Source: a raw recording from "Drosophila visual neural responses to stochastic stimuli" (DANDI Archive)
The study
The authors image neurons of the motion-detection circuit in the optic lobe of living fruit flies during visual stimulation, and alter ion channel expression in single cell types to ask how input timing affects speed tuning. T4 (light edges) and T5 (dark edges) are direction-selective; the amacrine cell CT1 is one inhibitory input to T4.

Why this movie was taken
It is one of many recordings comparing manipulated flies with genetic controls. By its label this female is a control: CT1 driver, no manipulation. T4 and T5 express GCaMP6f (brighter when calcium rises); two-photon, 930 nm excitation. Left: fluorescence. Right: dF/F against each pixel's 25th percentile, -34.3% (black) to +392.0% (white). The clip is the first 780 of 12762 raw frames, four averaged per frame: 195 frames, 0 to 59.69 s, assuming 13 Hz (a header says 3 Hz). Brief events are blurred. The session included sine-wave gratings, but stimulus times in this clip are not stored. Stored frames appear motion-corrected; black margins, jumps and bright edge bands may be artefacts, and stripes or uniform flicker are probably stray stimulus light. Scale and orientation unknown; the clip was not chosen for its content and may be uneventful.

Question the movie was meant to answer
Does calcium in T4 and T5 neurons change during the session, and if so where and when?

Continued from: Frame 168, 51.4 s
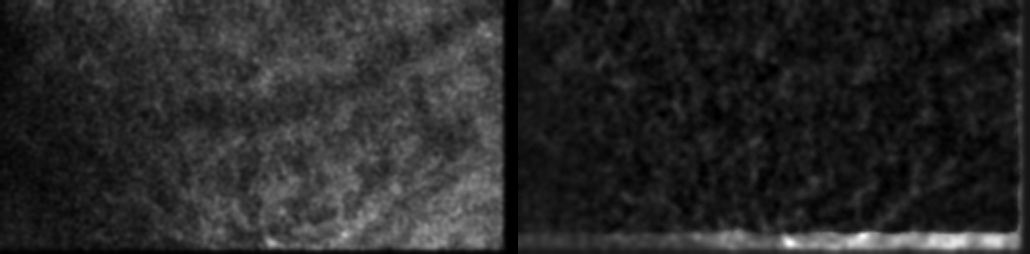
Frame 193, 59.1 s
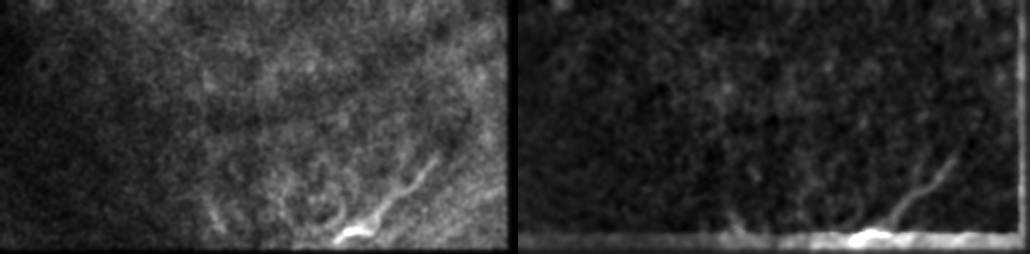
T4 and T5 neurites become active again at the end of this interval, after several quiet seconds. From 57.8 s the oblique strands brighten, by about a quarter at 58.5 s, and a short segment shows in the dim neuropil. A bright base appears at the edge of the field at 58.5 s, and by 59.1 s it is thick and saturated, with a thin, slightly kinked process running inward, perhaps a bouton or branch point joined to an axon. The base overlaps the artefactual edge band in dF/F, but it is just as conspicuous in raw fluorescence. The process roughly follows faint strand segments already visible at 56.6 and 57.8 s, and the dark band barely moves, which suits GCaMP6f brightening within an existing neurite. A curved process and a separate short segment emerge alongside it.

Three of five other flies brighten clearly from about 57.5–58.5 s, which favours a visual response over a chance shift of focus. Earlier, neuropil stays near baseline through 55.4 s. A small group of spots, possibly boutons, appears at 56.6 s and is gone by 57.8 s. By 59.1 s the median neuropil is about 10% above its resting level.

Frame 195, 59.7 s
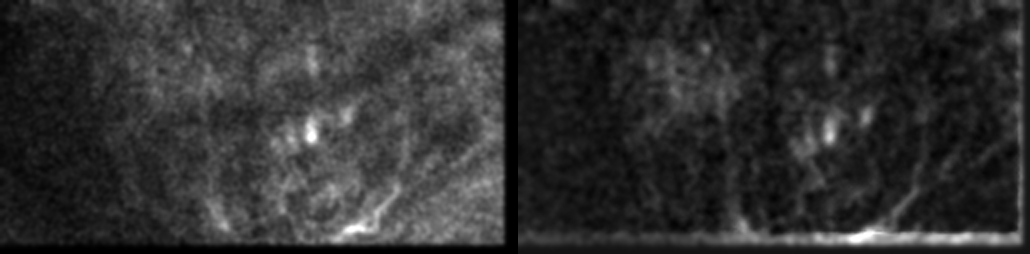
A small group of T4 or T5 boutons probably undergoes a local calcium rise as the clip ends, while activity moves on from the edge neurite. Between 59.4 and 59.7 s, several compact spots stand out beside the dark band, with a weaker one across it, in both raw fluorescence and dF/F. One brightens where a faint patch was already visible at 59.1 and 59.4 s, while the brightest has no clear precursor. The border barely moves in this second step, and GCaMP6f can rise this fast.

The edge neurite fades from its far end. Its outer part dims by 59.4 s, and by 59.7 s the remaining shaft continues into a steeper, fainter branch while its base shrinks. Calcium falling in one cell as another is recruited would suit this, though a small depth change could contribute. A broad patch of neuropil also rises, and the median neuropil reaches about 15% above its resting level and is still climbing. At least two other flies are also strongly active at 59–60 s, so the clip probably stops during a shared visual response.

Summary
T4 and T5 compare inputs from neighbouring points in visual space and, from other work, send direction signals to lobula plate layers; CT1 contacts the null-direction side of both (PMC7069908). In this control that circuit should be intact, and calcium entry should brighten GCaMP6f in the neurites responding to motion.

Quiet stretches (about 4–8, 28–32.5 and 49–57 s) alternated with responses. The oblique strands nearly doubled at 9.5–10.2 s. Activity then crossed the neuropil from the dim margin at 11.7–13.5 s, through a saturated cluster (12.3 s) to a zigzag neurite. It repeated at 24.0–25.8 s in many of the same neurites, ran the opposite way at 33.8–35.4 s and, weakly, at 46–48 s, and began again at 58 s. Broad neuropil fluorescence rose 35–40% at 13.5 s and about 26% at 35.1 s. A uniform part, clearest at 15–20 s, fits stray stimulus light. The focal plane drifted mainly at 37–50 s, when little was bright.

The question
Yes. Calcium very probably changed, mostly in small groups of neurites lit in turn, with a broader rise around the strongest responses. Before 37 s the texture of the neuropil barely changed while bright structures came and went, so focus shift is not the main cause, and border jumps came largely from image alignment. The same zigzag and margin cluster lit twice. Five other flies, apparently under the same protocol, brighten at matching times (all five near 12 and 35 s), and where they respond clearly at 12, 24, 35 or 47 s their activity mostly travels the same way. This points to visually evoked responses, although stimulus times are not stored. T4 cannot be told from T5.

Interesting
1. Activity crossed the tissue in opposite directions: one way at 11.7–13.5 and 24.0–25.5 s, the other at 33.8–35.4 s, and in other flies too. This probably shows an edge or bar sweeping the retinotopic map in reverse. Fairly confident. Test: align all 12762 frames to stimulus position and map each neurite's receptive field.

2. Strong responses came about every 12 s (near 12, 24, 35, 47 and 59 s), as in other flies. A stimulus schedule is far likelier than rhythmic brain movement. High confidence in the shared timing. Test: compare with stimulus logs and record in darkness.

3. The oblique strands rose before the neuropil at 8.6–9.2 and 32.9–33.5 s. They may be axons serving the side of the map the stimulus reaches first. Moderate confidence. Separately, a central spot stayed on at 15.7–21 s after the wave, perhaps sustained calcium in one cell. Test: label single T4 or T5 cells with a calcium-insensitive red marker.

